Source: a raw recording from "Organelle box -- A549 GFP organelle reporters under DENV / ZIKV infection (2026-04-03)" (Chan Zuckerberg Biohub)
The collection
Live A549 human lung adenocarcinoma cells, each well carrying one GFP-tagged organelle marker, were imaged in 3D every 6 h with dengue virus, with Zika virus or uninfected, as a resource for following organelles and cell shape. Nobody chose this recording for what it shows, so it may be uneventful.

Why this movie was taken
It is one of nine dengue fields with this marker, all from well C3; fields may overlap and are not independent replicates. Left: GFP-tagged PNPLA2, a marker for lipid droplets, as a spinning-disk maximum projection that may miss part of the cells' depth (gamma 0.7, fixed contrast, brightest parts can saturate). Right: label-free phase, one plane, reconstructed from brightfield. Scale 0.352 µm per pixel. There are only four frames, at 0, 6, 12 and 18 h after the first; filming began a few hours after virus was added, and the dose is not given. No channel shows which cells are infected. Cells can move, divide or detach unseen between frames. Bleaching, drift and focus are uncorrected. Zika (well D3) and uninfected (wells A3, B3) fields are the comparisons.

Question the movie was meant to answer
In a well given dengue virus, do the PNPLA2-GFP signal and the cells' shape, number or attachment change over 18 h, and if so, how does that compare with uninfected and Zika fields?

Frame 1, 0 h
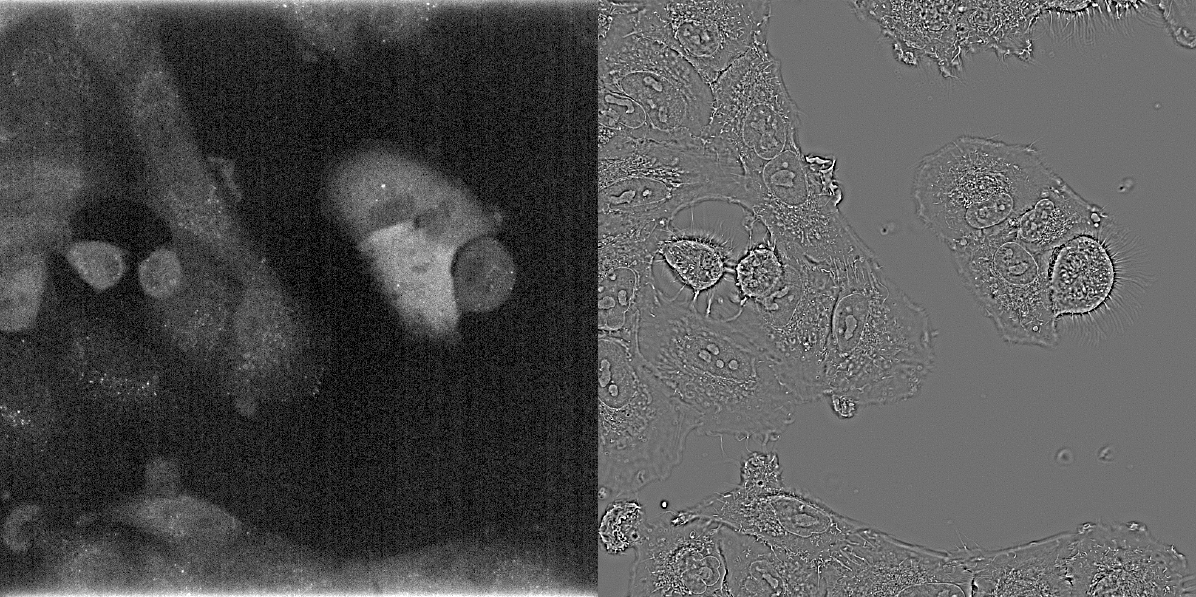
These A549 lung epithelial cells carry GFP-tagged PNPLA2 (adipose triglyceride lipase), the enzyme that starts breaking down the triglyceride stored in lipid droplets. In other cells it moves between cytosol, ER and droplet surface, where ABHD5 activates it and the fatty acids it frees can feed mitochondria or membrane synthesis. Dengue is known from other work to draw on this store: its capsid protein binds droplets, and infection can trigger their breakdown by lipophagy. The experiment asks whether marker distribution, cell shape or attachment shifts over 18 h.

At this first time point most PNPLA2 appears diffuse in the cell body, with small puncta, probably droplets, scattered through some cells. Level differs strongly between neighbours: one cell in the isolated island far outshines those touching it, which more likely reflects uneven tag expression than infection.

Most cells are flat and well attached, with clear nuclei and nucleoli, and border open substrate into which they could spread. One island cell has rounded up, held by radiating retraction fibres, probably for mitosis. Two rounded cells joined by a short bridge in a gap in the sheet are probably daughters finishing division, though early detachment would also round cells. Nothing here identifies infected cells, and because virus was added hours earlier, this is not a pre-infection baseline.

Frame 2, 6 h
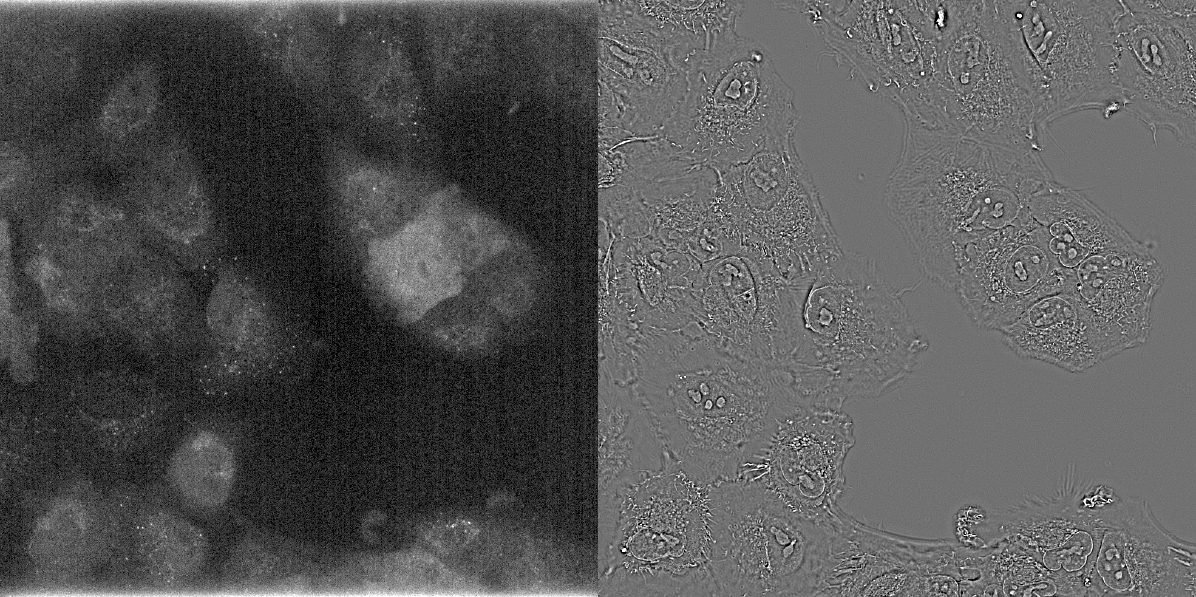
The A549 cells spend this interval dividing, spreading and closing gaps, with no visible sign of infection damage. In the island, two flat, similarly dim cells with clear nuclei now sit where the rounded cell was, supporting the earlier reading of mitosis. The two bridged cells are gone from their gap, now filled by flat cells. They probably re-spread as daughters, though detachment and infilling by neighbours went unobserved.

The upper sheet has advanced, and the island's large upper cell has extended a broad, thin lamella that meets it, probably by actin-driven protrusion. The channel between the left and lower sheets has also closed, and cells now cover roughly 70% of the field, up from about 55%.

PNPLA2 stays mostly diffuse, with sparse puncta persisting in several cells, so wholesale droplet gain or loss is not evident. The brightest island cell has dimmed by about an eighth but still outshines its neighbours, and the cytoplasm of the spreading upper cell has dimmed by about a third. Typical signal across the cell-covered area has not fallen, so uniform bleaching is a weaker explanation than flattening, which spreads the same enzyme into a thinner layer. Focus or lower protein level remain possible, and the dimming cannot be read as dengue-driven lipolysis or lipophagy.

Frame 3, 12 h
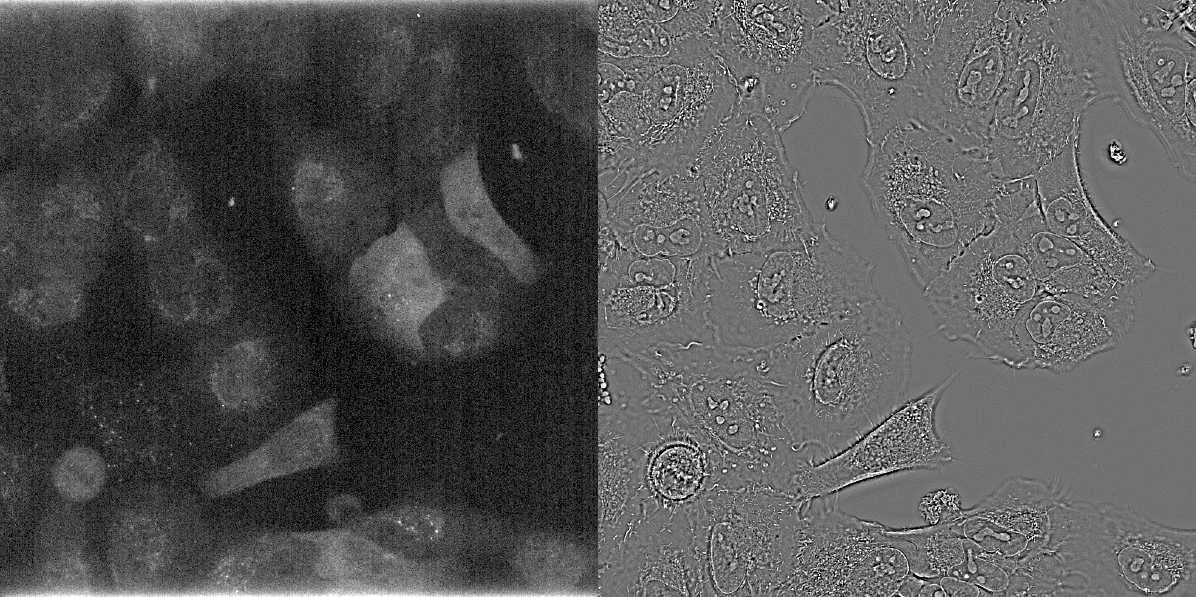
The A549 cells keep migrating and merging into one sheet. The left and upper sheets have joined across the channel that separated them, and the island now has a broad junction with the upper sheet. At the open edge, though, one wedge-shaped cell looks tense. It is probably the moderately PNPLA2-positive cell that sat at that edge at 6 h. Its sides are straight and thickened, its free edge is concave between two pointed corners drawn out into fine tethers, and its narrow end still touches the left sheet. With no thin lamella visible on it, the shape suggests myosin tension pulling against a few remaining adhesions more than active advance, although a migrating cell between protrusions could look alike. A similarly bright island cell has stretched along the margin between two anchor points, its concave edge also suggesting tension.

A cell in the lower left sheet has rounded up while its neighbours stay flat, consistent with mitosis, though early detachment is possible.

The brightest island cell has dimmed further and now shows a few puncta over its diffuse PNPLA2. The enzyme may have moved onto droplets there, but changed focus or cell shape could also reveal them. Small particles, some bright, lie on the substrate and may be cell debris. With most cells attached, dengue damage is not evident.

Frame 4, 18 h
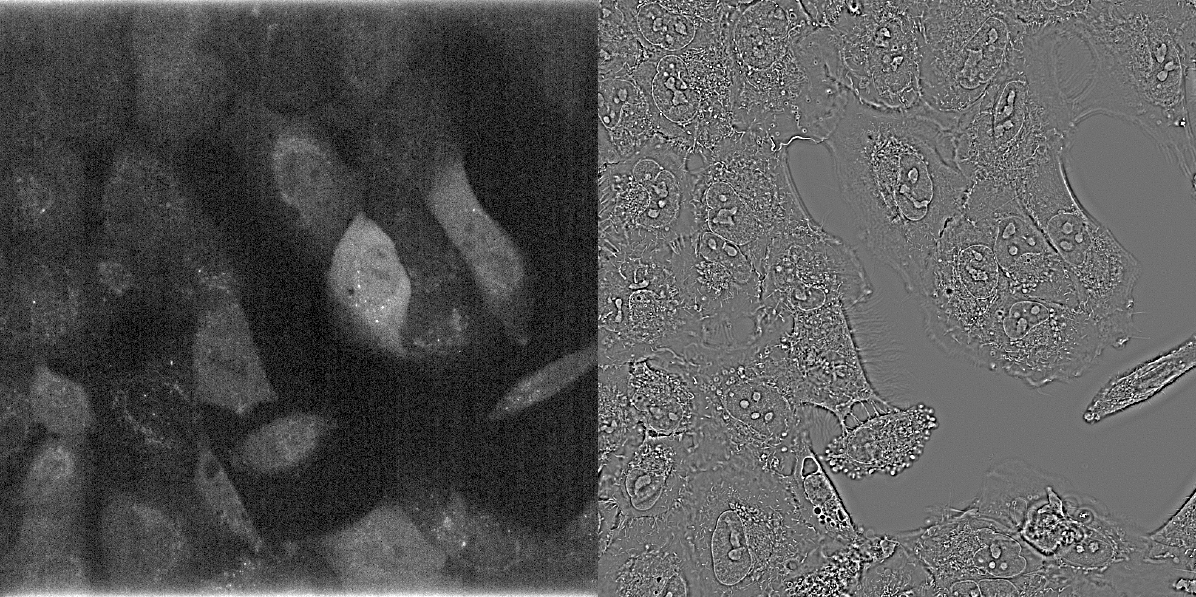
Several A549 cells along the open gap have now contracted, extending the tension seen there at 12 h, even as the sheet elsewhere keeps spreading and total cover edges up from about 78% to 80%. One at the left sheet's edge trails many fine, parallel retraction fibres about 16 µm long, showing its margin recently pulled back, probably as myosin tension exceeded adhesion. Next to it, an oval cell with a knobbly, blebbing border hangs on by strands. It may be the former wedge cell, contracted to roughly half its area. A vacuolated narrow cell looks stressed or dying. A crumpled, refractile body over the lower sheet, beside an intact flat nucleus, is probably a dead cell or its remnant. Dengue, ordinary cell death and, for some, migration could explain these. Uninfected fields also show gap-edge cells on strands and retraction fibres, so contraction alone does not mark infection.

Most cells remain flat, and two similarly bright cells now lie where the lower-left cell had rounded, supporting mitosis.

The brightest island cell has become slightly longer and narrower, and brightened again, with more PNPLA2 puncta beside its nucleus. That is compatible with recruitment to droplets, but a thicker cell body or changed focus could raise both signals. A spindle-shaped cell newly in view also carries puncta, but diffuse PNPLA2 still dominates.

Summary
PNPLA2 begins triglyceride breakdown at lipid droplets. In these A549 cells most tagged enzyme stays diffuse, with a minority in puncta that are probably droplets. Its level differs strongly between neighbours throughout.

At 0 h, rounded cells in the island and in a gap in the sheet were probably dividing or finishing division. By 6 h flat cells occupied both places, two of them similarly dim in the island, which supports mitosis there. The cells spread and migrated, joining island and sheets, and raised their cover of the field from about 55% to 69%, 78% and 80%. A cell that rounded at 12 h was followed by two similarly bright flat cells at 18 h, again consistent with division.

One edge cell already looked tense at 12 h. At 18 h several cells bordering the gap had contracted: one trailed retraction fibres, one had a knobbly border and a narrow one was vacuolated. A refractile body over the lower sheet was probably a dead cell or remnant. Most cells stayed flat. The brightest island cell, mostly diffuse at 0 and 6 h, showed a few puncta at 12 h and clearer ones at 18 h, alongside a change in its shape.

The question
Cell shape and attachment change: spreading and sheet closure dominate, and a few edge cells contract or look stressed by 18 h. There is no evident widespread cell loss, but division, movement through the field and unseen detachment prevent a reliable count. PNPLA2 in the brightest cell falls by about a quarter from 0 to 12 h and partly recovers at 18 h, so bleaching alone cannot explain its course; spreading and thickening of the cell, or focus, could. The number of puncta standing out from their surroundings stays roughly level across the field.

The comparison gives no sign of a dengue-specific effect. Three uninfected fields, one Zika field and a second dengue field also gained cover and kept mostly diffuse PNPLA2 with scattered puncta. Fixed-threshold puncta per covered area fell in all of them, by about 28% here, 28% with Zika, 40 to 44% without virus and 57% in the other dengue field, so the fall cannot be credited to virus. Uninfected edge cells also contract, hang by strands and trail retraction fibres. The blebbed border with a vacuolated neighbour was not matched at 18 h in those three uninfected fields, or in the second dengue field. With one cluster, unmarked infection, no pre-infection frame and one well per virus, this shows neither an effect nor its absence. Other work does not give one expected direction either: dengue depleted droplet triglyceride by lipophagy in one line of work (PMC3185800) but tripled droplet number in BHK cells by 48 h (PMC2760139).

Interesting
1. The brightest island cell gains distinct PNPLA2 puncta as it lengthens and narrows. The enzyme may be moving onto droplets, perhaps as lipolysis begins. Confidence is low, because the whole cell brightens too and thickness or focus may have changed. A neutral-lipid dye with full z-stacks, ABHD5 co-labelling and a PNPLA2 inhibitor would test whether the puncta are droplets and whether lipid is being consumed.

2. Contraction at 18 h clusters in cells bordering the gap. Weaker neighbour support and high tension could make edge cells retract, as edge cells also do without virus, or infection could spread locally. I am fairly sure of the retraction but unsure of its cause. Imaging every few minutes, with a death dye and dengue antigen staining afterwards, would separate migration, death and infection.

3. Neighbouring cells keep very different PNPLA2 levels, while probable daughters start alike. The island pair match at 6 h but look less alike at 12 and 18 h, though glow from bright neighbours and cell thickness blur this. Expression may be inherited through division, and could alter droplet turnover. The heterogeneity is clear; inheritance is tentative. Lineage tracking with per-cell GFP and lipid measurements would test it.

